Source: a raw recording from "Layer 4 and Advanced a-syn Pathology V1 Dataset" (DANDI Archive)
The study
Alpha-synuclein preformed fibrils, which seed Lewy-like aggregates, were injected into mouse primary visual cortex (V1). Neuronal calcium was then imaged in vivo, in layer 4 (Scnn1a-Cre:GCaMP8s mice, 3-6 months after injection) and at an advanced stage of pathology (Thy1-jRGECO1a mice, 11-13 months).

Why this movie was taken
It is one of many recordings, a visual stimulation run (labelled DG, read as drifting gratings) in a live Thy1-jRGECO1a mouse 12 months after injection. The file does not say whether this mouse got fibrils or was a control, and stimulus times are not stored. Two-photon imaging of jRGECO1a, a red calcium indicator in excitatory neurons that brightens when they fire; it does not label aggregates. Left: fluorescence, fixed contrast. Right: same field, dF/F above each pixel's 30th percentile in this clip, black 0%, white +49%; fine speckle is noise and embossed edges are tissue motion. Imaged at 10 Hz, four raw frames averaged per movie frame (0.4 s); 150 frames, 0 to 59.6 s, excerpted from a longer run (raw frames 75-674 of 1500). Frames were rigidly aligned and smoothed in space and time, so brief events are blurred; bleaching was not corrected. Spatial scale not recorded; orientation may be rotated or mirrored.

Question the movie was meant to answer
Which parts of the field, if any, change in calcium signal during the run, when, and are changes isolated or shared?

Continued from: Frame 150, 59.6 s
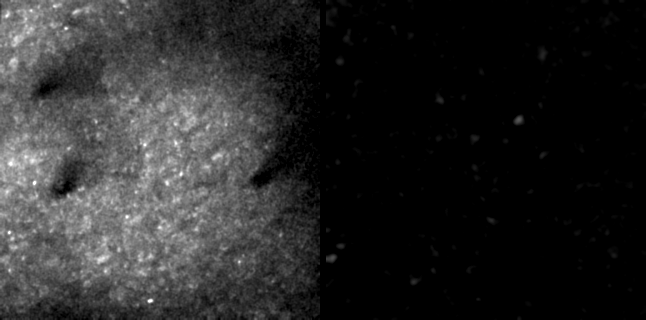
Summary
Excitatory neurons in V1 fire spike bursts that admit calcium and brighten jRGECO1a. Cell bodies report mainly their own spiking, while neuropil pools the signals of many dendrites and axons. About ten compact sites were active at 0.0 s and had mostly faded by 0.8 s. Small, changing sets of neurons then fired in turn. Most signals lasted about 1.2 s at half height, of which some 0.8 s is smoothing, so the bursts may be brief. Broader recruitment accompanied or followed neuropil rises near 12.4-13.6, 32.0 and 39.2-40 s, although focus shifts weaken these cases, especially the first. Some cells fired without a neuropil rise: an upper-left cell at 27.2 s, a bottom-central cell peaking at 36.4 s, and an upper-left group at 46.4 s.

Firing was also rhythmic. Many cells fluctuated at a period of 4.0 s, in two main groups about half a cycle apart, although few responded strongly on every cycle.

The neuropil fluctuated around a falling level, losing about a fifth between the first and last ten seconds. Rebounds at 28.8, 37.2 and 48.0-49.2 s show that bleaching is not the whole explanation. Steady bright puncta kept their contrast, which argues against steady defocus or falling laser power, so waning input or arousal is plausible. Bleaching of the dimmer indicator remains possible if the puncta are another material.

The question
The movie answers this partly. It clearly shows change in scattered compact sites, probably cell bodies, throughout the field, and in the neuropil; vessels remain dark. Most cellular changes are staggered and either isolated or shared by a few cells. At 32.8 s, for example, separate neurons are bright against low neuropil, and at 47.6 s one upper-left cell dominates. The neuropil change is shared: distant parts of the field rise and fall together. Focus shifts leave the size of this shared component uncertain. Timing is not random: activity patterns resemble those 4, 8, 12, 16 and 20 s earlier and are unlike those at the half-way delays. This suggests locking to a repeating stimulus, but missing stimulus times prevent any conclusion about which grating each cell prefers, and missing treatment prevents any about alpha-synuclein pathology.

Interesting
1. A lower-left cell fired near 5.2, 9.2, 17.2, 21.2, 25.2, 29.2, 37.2 and 57.2 s, all gaps being multiples of four seconds. Over half of the responsive sites show excess power at 4.0 s, against about one in seven at neighbouring periods. The same 4.0 s excess appears in four other recordings, covering three mice in all, while image sharpness does not share it. A grating cycle of about 4 s is the simplest explanation. Confidence in the rhythm is high, in its cause moderate. Test it by aligning the full run to recovered stimulus times.

2. Two different cells below the right vessel, easily confused, fired at different times: the nearer one around 21.6, 25.2, 45.6 and 57.2 s, the further one around 19.6 and 32.8 s. Their preferred half-cycles also differ, so neighbours may favour different stimuli or different parts of one cycle. Confidence in their separation is high, in tuning low. Test by tracing both through the run against orientation.

3. Neighbouring upper-left cells brightened together by 46.4 s; one kept firing until 48.0 s after the others faded. Shared input followed by different intrinsic or synaptic drive could explain this. I am fairly confident of the event, but not of coupling. Test pairwise correlations against distance across the session, after motion and neuropil correction.

4. Some raw puncta, notably one near the bottom edge, stay bright throughout. They could be lysosomal indicator, known in these mice (PMC6181368), or age-related lipofuscin. Their persistence is clear, their identity a guess. Test with spectral imaging, unlabelled age-matched mice and LAMP1 staining.

